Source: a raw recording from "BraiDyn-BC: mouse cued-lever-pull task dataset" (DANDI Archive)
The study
25 water-restricted, head-fixed mice were trained over 15 sessions to pull a lever with the right forelimb within 1 s of a tone and hold it for a water drop, while calcium activity across the dorsal cortex and behaviour were recorded. Mice were also imaged at rest and, after training, under anaesthesia with sensory stimulation.

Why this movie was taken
It is one excerpt of many, not chosen for its content, collected to relate cortex-wide activity to movement and learning. Female VGluT1-Cre::Ai162 mouse VG1-GC#87, 113 days old, awake, training day 15. GCaMP6s in excitatory neurons reports population activity, imaged through intact skull. Left panel: blue-excited fluorescence, fixed contrast. Right panel: blue minus violet dF/F (brighter = more active; some vessel signal may remain), against each pixel's 25th percentile, -7.3% to +32.8%. Olfactory bulbs top, visual cortex bottom, left hemisphere left. 199 frames, each averaging 9 raw frames (about 0.3 s), 0 to 59.4 s; no scale recorded. Tones (0.2 s): 3.9 s (pull too short), 16.5 and 52.6 s (successful), 40.9 s (missed). Water: 16.8, 52.8 s. Many other pulls and licks occurred between tones. Brief events are blurred by averaging.

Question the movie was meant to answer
Does cortical activity change around tones, pulls, licks, water and body movement, and if so where and when?

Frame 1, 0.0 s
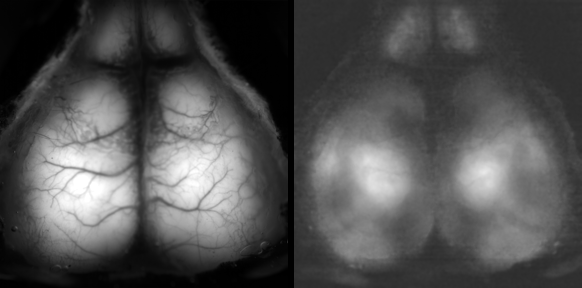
Excitatory neurons across the dorsal cortex of this awake, trained mouse are being sampled as a population: calcium entering active cells makes GCaMP6s fluoresce, and each pixel pools cell bodies and the neuropil above them through the skull. The olfactory bulbs lie in front of two hemispheres, where frontal motor areas, central and lateral somatosensory areas, midline retrosplenial cortex and posterior visual cortex exchange signals with thalamus and one another. In other work, the cued pull engages motor and forelimb sensory circuits, and licking engages orofacial ones; here the question is which areas follow tone, pull, reward or other movement.

Nearly 4 s before the first tone, the cortex is already active. The strongest activity forms a matching focus in each hemisphere, about 25% above reference, probably limb and trunk somatosensory cortex, with weaker activity in lateral somatosensory and visual regions and in the bulbs. Frontal and retrosplenial cortex are comparatively quiet. No pull or lick is logged here, so this bilateral pattern fits feedback from posture or limb movement better. The load sensor reads slightly below its session average over 0 to 2 s, so any large movement probably came before recording began, and GCaMP6s's slow decay would carry its trace forward. Spontaneous arousal could also contribute. The raw fluorescence mainly shows resting indicator brightness and the vessels that mask it.

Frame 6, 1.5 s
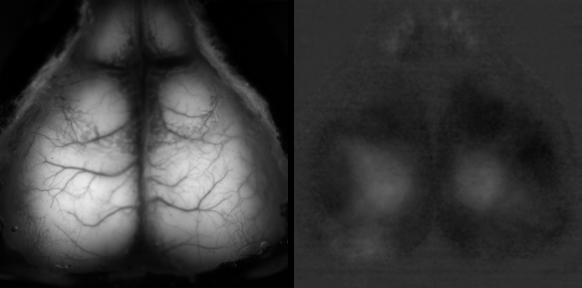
The cortical activity episode ends well before the first tone. Central somatosensory neurons in both hemispheres are still being driven at first, since their GCaMP6s signal rises slightly to a peak near 0.3 s, so the opening pattern was not just leftover indicator decay. It then falls over about a second, leaving two faint foci. As firing drops, cells clear calcium and GCaMP6s releases it slowly, so spiking probably fell sooner than the signal did.

Areas disengage in sequence. Frontal cortex fades first and is below its reference level by about 1.2 s, with right lateral somatosensory cortex following, while central somatosensory and left posterior visual cortex linger. The bulbs hold until 1.2 s, then drop abruptly, perhaps as a bout of sniffing ends. The order could mean motor output stopping before sensory feedback fades, but neither the lever nor the lick sensor registers anything, so only posture or unlogged limb and face movement could supply it. The frontal dip is small and present in the uncorrected fluorescence too. Reference here is each pixel's 25th percentile, so dipping below it means relatively quiet, not necessarily actively suppressed.

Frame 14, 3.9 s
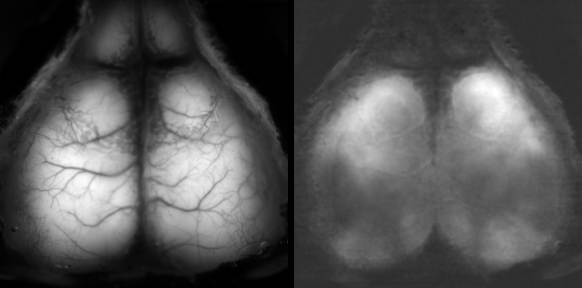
Frontal motor cortex re-engages well before the tone and before any recorded action, so this cortical episode begins without the cue. Excitatory neurons in both anterolateral frontal areas rise abruptly at 2.1 s, while the old central somatosensory foci fade by 2.4 s. That is 1.9 s before the first lick contact (4.0 s) and 2.2 s before the pull (4.3 s). A focus in right lateral somatosensory cortex, probably whisker or face territory, strengthens through 3.0 s, with a weaker left counterpart. Posterior visual cortex dips below reference at 2.7 to 3.0 s, then rises with most of the dorsal cortex by 3.6 s. Preparing to lick or pull, perhaps with whisking and rising arousal, could produce this sequence; in other mice, activity seconds ahead of a self-initiated lever pull predicted it (PMC9671502).

At 3.9 s, around the tone, frontal and anterolateral cortex brighten sharply on both sides. The left signal reaches farther back, perhaps into forelimb somatosensory cortex, yet the right frontal area is brightest, about 31% against 25% on the left. Because the rise was already under way, and this averaged frame holds both the tone and the first licks, cue and movement cannot be separated.

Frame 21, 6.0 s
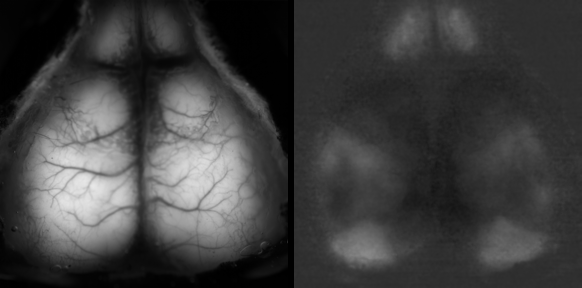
Cortical activity passes from frontal motor areas to left somatosensory cortex, as expected when a right forelimb pull sends touch and limb-position signals through the thalamus to the opposite hemisphere. Frontal activity is already waning at 4.2 s while a left focus, probably forelimb cortex, brightens to about 30% at 4.5 s against 17% at the matching right site, and stays strong through 4.8 s. The lever is pulled from 4.3 to 5.3 s, so the timing fits the too-short pull well. The mouse licks from 4.0 to 5.3 s and body load is above average, which probably explains the broader bilateral rise, including lateral face territory.

The midline flare at 4.2 to 4.5 s follows the sagittal sinus and a tributary vein and begins with the licks and pull, so it is not retrosplenial firing. The image does not shift sideways measurably, so a change in venous blood, perhaps from effort, or movement out of focus is likelier.

By 6.0 s, with lever and tongue still, frontal and midline cortex are below reference and somatosensory activity is faint. Visual cortex stays active on both sides, while the bulbs rise from 4.5 s and remain active, perhaps through sniffing. These areas therefore outlast the motor episode and follow a partly different drive.

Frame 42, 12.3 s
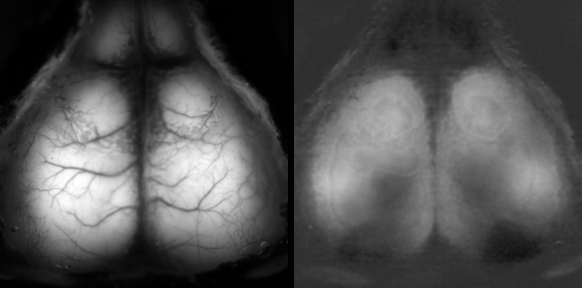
Without a tone, the cortex activates around two brief bouts of pulling and licking, then begins a larger activation ahead of a third. From near-uniform quiet at 7.2 s, with somatosensory and posterior cortex well below reference, frontal motor neurons jump to about 15% at 7.5 s as the lever is pulled and the lick sensor touched (both 7.5 to 7.7 s). Lateral somatosensory cortex, probably face or whisker territory, peaks next at 7.8 s, and by 8.4 s only visual cortex and the bulbs remain. A weaker version accompanies licking from 9.2 to 10.0 s and a pull at 9.5 s, with central and lateral somatosensory foci on both sides. The intervening dips are therefore gaps between bouts of action, not simply spontaneous fluctuations of quiet wakefulness.

At 11.4 s left lateral somatosensory cortex holds a focus amid quiet neighbours. Frontal cortex rises from 11.7 s, and by 12.3 s frontal motor, lateral somatosensory and midline retrosplenial cortex are active on both sides, with the parietal region between them weaker. No pull or lick has yet been logged and body load was low, so movement preparation, whisking or arousal fits better than limb feedback. Right posterior visual cortex and the bulbs are below reference, so activation is selective.

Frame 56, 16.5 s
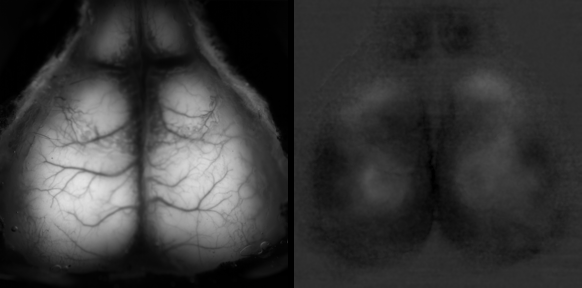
The broad activation becomes cortex-wide around a brief untoned lick and pull, breaks up, then gives way to a limb and trunk episode and a faint frontal response around the second tone. Frontal cortex peaks at 12.6 to 12.9 s, with licks at 12.7 to 12.9 s and a pull at 12.9 s, as parietal and visual cortex join. So frontal cortex led the action by about 0.7 s. By 13.8 s frontal and lateral activity has collapsed, leaving visual cortex, central somatosensory cortex and the bulbs active. The paired somatosensory foci then strengthen again to 15.0 to 15.6 s, the right forelimb site slightly exceeding the left, with no pull or lick. Renewed input, probably from posture or limb movement the lever does not capture, must add to any indicator decay.

At 16.5 s most of the cortex, including retrosplenial and lateral somatosensory areas, is below reference, but bilateral anterolateral frontal bands stand out, stronger on the right. They are faint, about 3 to 5%, and the right one is just visible at 16.2 s, before the tone. This frame spans the tone and the start of the pull at 16.7 s, so cue response, preparation and movement cannot be separated. Anterolateral motor cortex is needed for lick planning in other work (PMC8285666), and these bands appear before water arrives.

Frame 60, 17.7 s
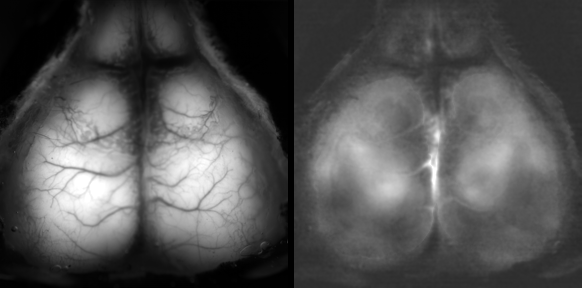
The successful pull and its reward shift cortical activity from frontal areas to somatosensory cortex. At 16.8 s, just after the brief pull at 16.7 s and as water arrives, excitatory neurons brighten over much of the cortex. The left central focus leads the right, but it lies at the probable hindlimb or trunk site rather than forelimb cortex, so postural adjustment fits as well as right forelimb feedback. The right catches up in part by 17.1 s while the frontal bands fade slightly. By 17.4 s each hemisphere holds an elongated active band, probably running from forelimb toward hindlimb and trunk cortex.

At 17.7 s frontal and lateral cortex rise again on both sides. The mouse has just begun its first logged licks for the water (17.4 s, 0.6 s after delivery) and a second, longer pull (17.4 to 18.5 s), so orofacial movement and renewed limb action probably drive this rise. Both left limb sites exceed the right, most at the hindlimb or trunk site. Medial frontal and much of visual cortex remain weaker. The sagittal sinus and its tributaries flare abruptly, as at 4.2 s when licking and pulling also began. This repeats a link to action, and venous blood change may inflate part of the last broad rise.

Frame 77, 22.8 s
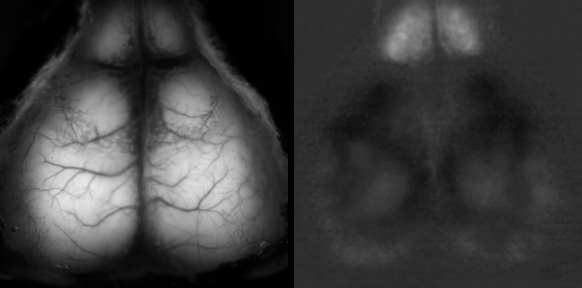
Cortical activity keeps growing after the reward, then shuts down almost everywhere within about a second. Limb and trunk somatosensory neurons plateau from 19.2 to 20.1 s, at least 2.4 s after water, while the load sensor records its strongest body movement of the clip, 4.3 times the session average from 18 to 20 s. Whole-body movement is therefore the likeliest drive, with pulls at 19.1 to 19.8 s and licking until 19.8 s adding to it. On the left, a probable forelimb focus separates from a hindlimb or trunk focus; the right hemisphere has a similar, more continuous band. Lateral foci, probably face or whisker cortex, join on both sides, and visual cortex strengthens through 20.4 to 21.0 s as limb activity wanes.

Between 21.3 and 21.9 s most of this is lost, visual cortex slightly outlasting the rest. Yet the lever stays pulled from 20.8 to 22.3 s, so the fall precedes its release: sustained holding alone does not keep these populations active. Blood-volume correction contributes, since the uncorrected fluorescence falls only about half as far in limb cortex. A faint rise at 22.5 s follows brief licks at 22.2 s. The olfactory bulbs, active from 18.6 s, stay strong throughout, so their drive, perhaps sniffing, is separate.

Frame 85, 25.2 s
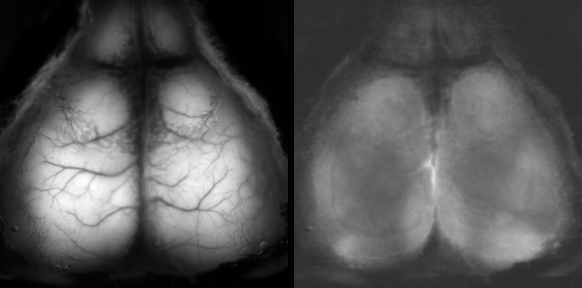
Without a tone, the cortex recovers from its post-reward shutdown through a midline network rather than the limb areas that dominated before. It is quietest at 23.1 to 23.4 s. By 23.7 s, excitatory neurons in medial frontal and retrosplenial cortex brighten together on both sides while lateral somatosensory cortex stays below reference. Anterolateral frontal cortex joins at 24.0 s, dips slightly, then strengthens by 24.9 s. Retrosplenial and secondary motor cortex are reciprocally connected in other work (PMC12014379). Central somatosensory cortex stays low and no pull or lick is logged after 22.4 s, so this 1.3 s lead suggests internally generated arousal or movement preparation rather than limb feedback.

Right visual cortex, already mildly active, brightens sharply at 24.9 s, with only a small left posterolateral focus, perhaps reflecting visual input or eye movement. At 25.2 s nearly the whole cortex rises, including limb areas, just after a pull and licking begin together at 25.0 s. The sinus flares again at this point, as around the earlier bouts, so venous change may inflate this step. The bulbs fade from 23.7 s as the cortex rises, further evidence of separate drive.

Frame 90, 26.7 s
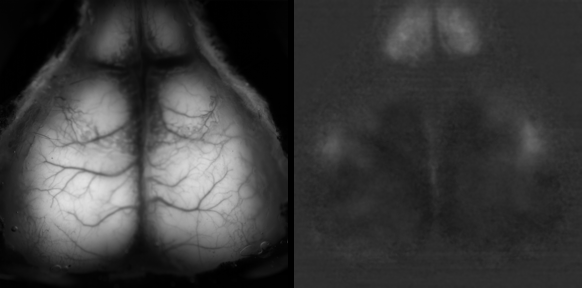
The untoned pull and lick bout now shifts activity from frontal to somatosensory cortex, the same order as around the earlier pulls. Central somatosensory neurons, low until 24.9 s, join within the first 0.2 to 0.5 s of the pull (25.0 to 25.9 s) and strengthen by 25.5 s. By 25.8 to 26.1 s they form active territories in both hemispheres while medial frontal cortex fades. The left has a distinct focus in probable forelimb cortex, but the right is nearly as strong, so limb, postural and orofacial feedback on both sides must add to that of the right forelimb. The sinus flare, still strong at 25.5 s, is mostly gone by 25.8 s.

Central and visual areas then collapse within about 0.6 s of the lever's release and the last lick (26.0 s), as expected if those movements supplied their drive. Uncorrected fluorescence falls nearly as far, so the blood-flow subtraction does not create the drop. By 26.7 s mainly two lateral foci persist, weak and slightly stronger on the right, probably in face or whisker cortex. Licking has ended, so whisking or lingering indicator could sustain them. The bulbs rise to a peak near 26.1 to 26.4 s as the cortex quiets.

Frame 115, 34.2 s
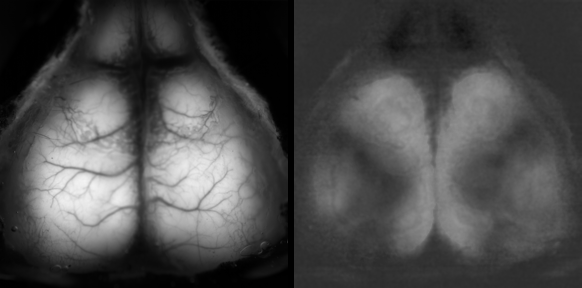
Three times without a tone the cortex activates, twice led by the frontal-midline network. Visual cortex is active first, mainly on the right at 27.9 s. Frontal motor neurons rise at 28.8 s, about 0.5 s before licking and pulling begin (29.3 and 29.4 s), and by 29.1 s retrosplenial and lateral somatosensory neurons join on both sides while central limb cortex stays near reference.

The pull lasts until 29.9 s. A left somatosensory focus, probably forelimb cortex, peaks at 30.0 s at about 19% against 10% on the right, and frontal and midline areas have fallen by 30.6 s. That asymmetry fits feedback from the right forelimb. A second pull and licking bout (31.2 to 31.9 s) recruits limb, retrosplenial and paired lateral foci, probably face or whisker cortex, but frontal cortex barely rises, about 3%. So a strong frontal response is not obligatory for a pull.

Nearly all the cortex is below reference at 33.0 s, then the frontal pattern returns at 33.9 s and includes retrosplenial cortex by 34.2 s, with no action logged. Its signal fills tissue beside the sinus, favouring neuronal activity over a venous flare. The bulbs are low at both 33.0 and 34.2 s, so their opposition to the cortex, noted earlier, is not strict.

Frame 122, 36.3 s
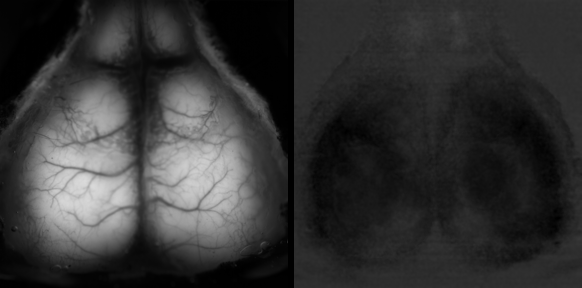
The frontal-midline activation now runs through a brief untoned pull and lick and on to shutdown. From 34.2 to 34.8 s the frontal and retrosplenial populations stay active as lateral and posterior cortex join, while central limb cortex lags. Licking begins at 34.8 s and the lever is pulled from 34.9 to 35.1 s, so this activity preceded the recorded action by about 0.9 s and fits preparation or arousal. The sinus and a tributary stand out most at 34.8 s, with the action rather than with the neuronal rise.

By 35.4 s medial frontal and retrosplenial activity has dropped. Left somatosensory neurons form an elongated band with probable forelimb and hindlimb foci, and the right has a more compact focus. The two forelimb sites are equally strong, about 17%, so feedback from the right pull cannot be the whole cause; bracing by the left limbs or shared arousal may add. Visual cortex brightens on both sides, perhaps through arousal or visual motion.

Everything then falls within about 0.9 s, lateral cortex deepest at 36.3 s. The uncorrected fluorescence falls just as far, so the drop is not produced by the blood-flow subtraction and probably reflects lost drive and indicator decay. The bulbs peak weakly at 35.7 s, then fade with the cortex, so their drive is only partly separate.

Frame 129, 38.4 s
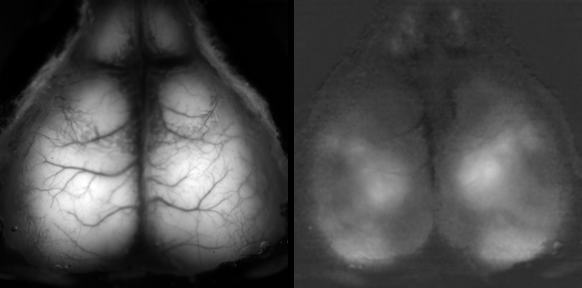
Within about two seconds, and again without a tone, the cortex goes from quiet through a weak frontal-midline activation to a somatosensory one. Activity is lowest at 36.6 to 36.9 s, so the shutdown had not yet bottomed out at 36.3 s. At 36.9 s medial frontal neurons, mainly left, are slightly above reference while limb and visual cortex remain far below. A brief pull and lick are logged at 37.0 to 37.2 s, and by 37.2 s frontal, retrosplenial and lateral foci, strongest in right face or whisker cortex, are active. Frontal cortex reaches only about 5% and rises with the action, so no clear preparatory lead is resolved here.

By 37.8 s frontal activity has faded, and paired limb-trunk and visual populations take over, then limb activity grows through 38.4 s, after the lever and tongue have gone still. The larger right somatosensory response and this timing argue against feedback from the right pull; posture, body or left-limb movement is more likely. Right anterolateral cortex joins late. The bulbs rise slightly after the action, probably through sniffing. The sinus shows little beyond its surroundings even at the pull, so a flare does not accompany every one.

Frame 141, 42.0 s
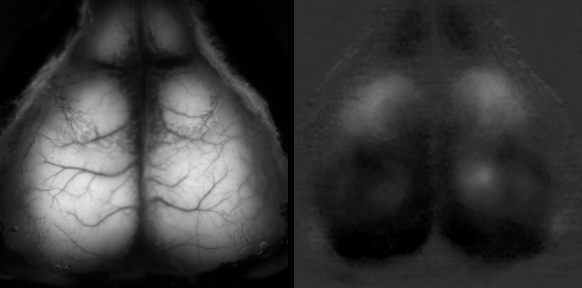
The missed tone reaches a cortex that is coming out of a limb and body episode, and draws a small, brief response rather than none. Central somatosensory neurons build to a peak around 39.6 to 40.2 s, strongest on the right, while the likely whisker territory beside them stays dim. No pull or lick is logged, but body load is raised (1.4 times average, 38 to 40 s), so limb or trunk movement, including the left limbs, explains this best. Paired medial frontal foci appear briefly at 39.6 s.

Much of this activity is already falling by 40.5 s, before the tone at 40.9 s. In the frames at 40.8 and 41.1 s frontal cortex rises on both sides by about 7 percentage points, and a narrow left lateral strip, in probable whisker or neighbouring auditory cortex, rises by about 12 with no right counterpart. Both shrink by 41.4 s. This could be a cue or startle response that did not become a pull, though one trial cannot prove the link. Anterolateral frontal bands then grow to 42.0 s, after the 1 s response window, still without movement at the lever or spout. Visual cortex ends far below reference, deepened by blood-flow correction, while a right limb focus persists. The bulbs, strong at 39.0 s, fall below reference by 40.5 s.

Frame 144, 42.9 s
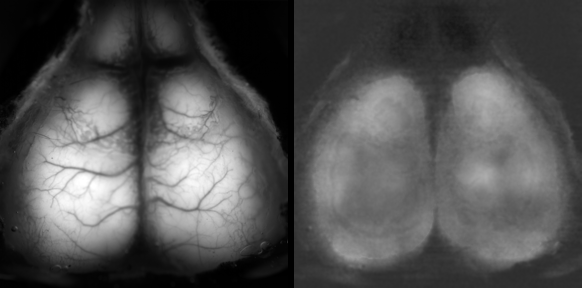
About 2 s after the missed tone, the cortex switches from near-total quiet to cortex-wide activation, too late to be a prompt cue response and with no reward to drive it. The frontal bands and the right limb focus first weaken at 42.3 s, as visual cortex stays far below reference, so frontal activity does not simply ramp into the episode. By 42.6 s, excitatory neurons in frontal, retrosplenial and lateral somatosensory cortex rise together, with a left lateral focus in probable face or whisker territory; visual cortex follows by 42.9 s.

No pull or lick is logged in this interval, and body load over 42 to 44 s is among the lowest of the clip. A late pull, licking or large body movement therefore cannot explain the rise; shared arousal, preparation, or a movement the sensors miss, such as whisking, is more likely. The right limb focus remains stronger than its left counterpart, which also gives no sign of right-forelimb feedback. The sinus stays dark, arguing against a venous flare, although blood-volume rebound may add to the near-uniform rise. The bulbs stay below reference, so this drive does not extend to them.

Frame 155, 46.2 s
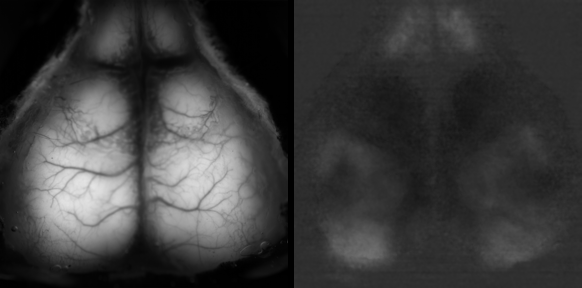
The untoned activation comes in two waves, and only the second, with pulling and licking, hands over to limb cortex. By 43.5 s the cortex-wide signal has partly collapsed, while frontal areas, lateral foci and visual cortex, strongest on the right, stay active. Licking starts at 43.8 s and runs to 45.3 s, with pulls at 43.8 to 44.0 and 44.3 to 45.1 s. Nearly all areas rise again from 43.8 s, and the sinus flares with its tributary by 44.1 s. The first wave thus led the action by about 1.2 s and could be preparation or arousal; venous change may inflate the second.

By 44.4 s medial frontal cortex is fading on the left as limb populations peak. The right focus is strongest at the probable hindlimb or trunk site, but a left forelimb focus appears, slightly exceeding its right counterpart during the pull, and by 45.0 s stands apart from a focus behind it. The pull plus bilateral posture feedback fits, and body load is raised (1.6 times average).

Bilateral limb bands outlast frontal activity at 45.6 s, then nearly vanish by 46.2 s, about a second after release, leaving visual cortex, mainly left. The bulbs, recruited by 44.1 s, peak late, near 45.3 to 45.6 s, and persist, perhaps through sniffing.

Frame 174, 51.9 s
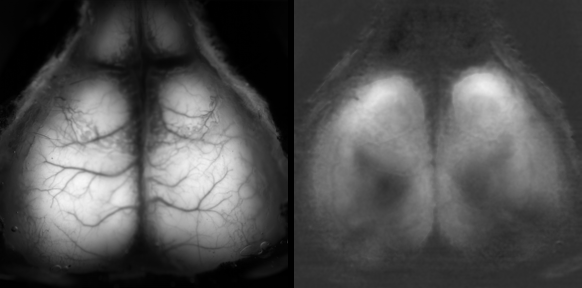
The cortex completes another untoned pull episode, then strongly engages the frontal network about 2 s before the last tone, so the cue cannot have triggered it. Somatosensory cortex is very quiet at 47.1 s; frontal motor cortex rises in the frame where pulling and licking begin (47.6 to 48.9 s), and most areas are active by 47.7 s. By 48.0 s there are separate left foci in probable forelimb and hindlimb or trunk cortex, both stronger than on the right, as right-limb feedback would predict. Frontal activity fades by 49.2 s. Left visual cortex keeps climbing to about 27% at 49.5 s, after the action ends, and outlasts the rest at 50.1 s.

Bilateral anterolateral frontal bands emerge at 50.4 s and strengthen through 51.0 s while limb cortex is still below reference. By 51.9 s frontal, retrosplenial and lateral populations are strongly active, frontal cortex at about 27%, while central limb cortex lags and the bulbs are low. No pull or lick is logged from 48.9 s, and body load from 50 to 52 s is the lowest of the clip. This strong frontal activity therefore develops while the mouse is nearly still, favouring anticipation or action preparation over an ongoing movement. The sinus stays dark, so a venous flare does not explain the rise.

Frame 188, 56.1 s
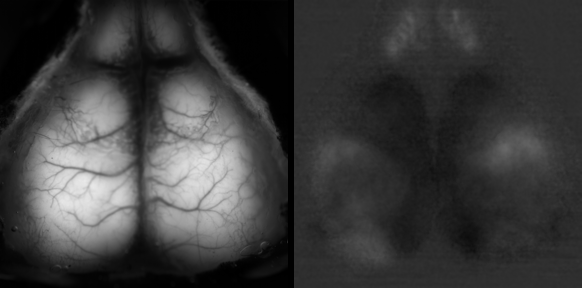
The last successful pull runs from frontal preparation through cortex-wide activation to limb, face and visual feedback, then shutdown. At 52.2 to 52.5 s, around the tone, limb and visual populations have joined the already active frontal-midline network. The first lick is logged at 52.7 s, the pull at 52.8 s and water at 52.8 s. The logged action thus starts within 0.2 s of the tone at 52.6 s, while the frontal rise started about 2 s before it, so the pull was probably prepared in advance. The sinus flare, peaking at 53.1 s, again accompanies the onset of licking and pulling.

By 54.0 s medial frontal activity has gone, while paired limb foci and neighbouring lateral foci, probably face or whisker cortex, stand out with visual cortex. The lever is held until 54.6 s and licking lasts to 55.5 s. The left forelimb site leads early, but the right is still strengthening at 54.3 to 54.6 s, so posture or left-limb movement must add to the right pull.

Most activity is lost by 55.5 s, sooner than after the first reward, so water does not set a fixed duration. By 56.1 s, with no action logged, frontal and midline cortex are below reference, while a right somatosensory focus and the bulbs, recruited by 53.4 s, persist.

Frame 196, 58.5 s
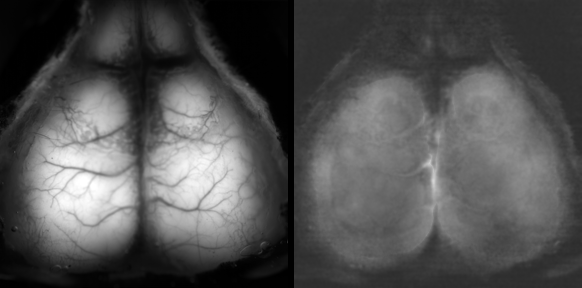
More than five seconds after the last water drop, and without a tone, the cortex goes from quiet to another activation, this time with frontal cortex and movement starting together. Activity is lowest at 56.4 s in medial frontal, retrosplenial and medial visual areas, and the bulbs lose most of their signal as well. By 57.0 s the recovery is diffuse and weak. A small right lateral focus, behind the limb focus seen at 56.1 s and probably in whisker cortex, appears at 57.3 s and persists at 57.6 s while limb and visual cortex sink again, so local sensory drive can continue without the rest.

At 57.9 s frontal cortex is still at or just below reference. At 58.2 s both frontal motor areas are strongly active, about 15%, and retrosplenial cortex weakly so, while limb and especially visual cortex remain low. The lever is pulled from 58.2 s and licks begin at 58.3 s, inside this averaged frame, so frontal cortex leads limb cortex here but not measurably the movement. At 58.5 s the whole dorsal cortex joins and the sinus and a tributary flare, as at other bout onsets. Visual cortex reverses within 0.3 s; the image does not shift measurably, but venous or blood-volume effects may inflate this rise. The bulbs remain weak.

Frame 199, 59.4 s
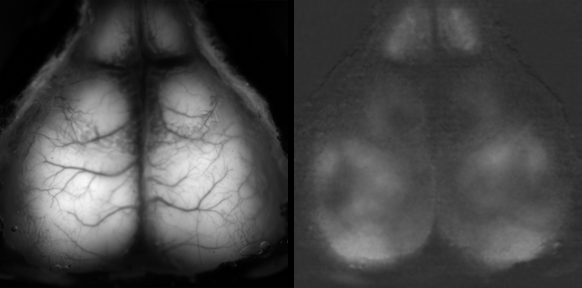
The last untoned episode hands over from frontal cortex to somatosensory and visual cortex while the mouse pulls (58.2 to 59.3 s) and licks (58.3 to 59.3 s), so these movements are the likeliest drive. At 58.8 s excitatory neurons in left central and both lateral somatosensory areas strengthen while the sinus flare weakens. By 59.1 s the flare has gone and frontal and retrosplenial activity has fallen sharply, leaving separate left foci in probable forelimb and hindlimb or trunk cortex, with forelimb and lateral foci on the right.

At 59.4 s the strongest points of left and right limb cortex are about equal, 12 and 13%, so feedback is bilateral and cannot come from the right pull alone; body load over 58 to 60 s is 1.6 times average. A dim patch behind the left lateral focus, probably whisker cortex, suggests that focus represents face or mouth, consistent with the licking. Visual cortex is strong on both sides, and the bulbs climb from 58.8 s, about half a second into the bout, perhaps with sniffing.

Across this minute, bilateral limb, lateral and visual activity rises and falls with the load sensor over 2 s bins (rank correlation about 0.7 to 0.9), whereas anterolateral frontal activity does so weakly (0.3). Sensory cortex therefore tracks movement more closely than cue or reward.

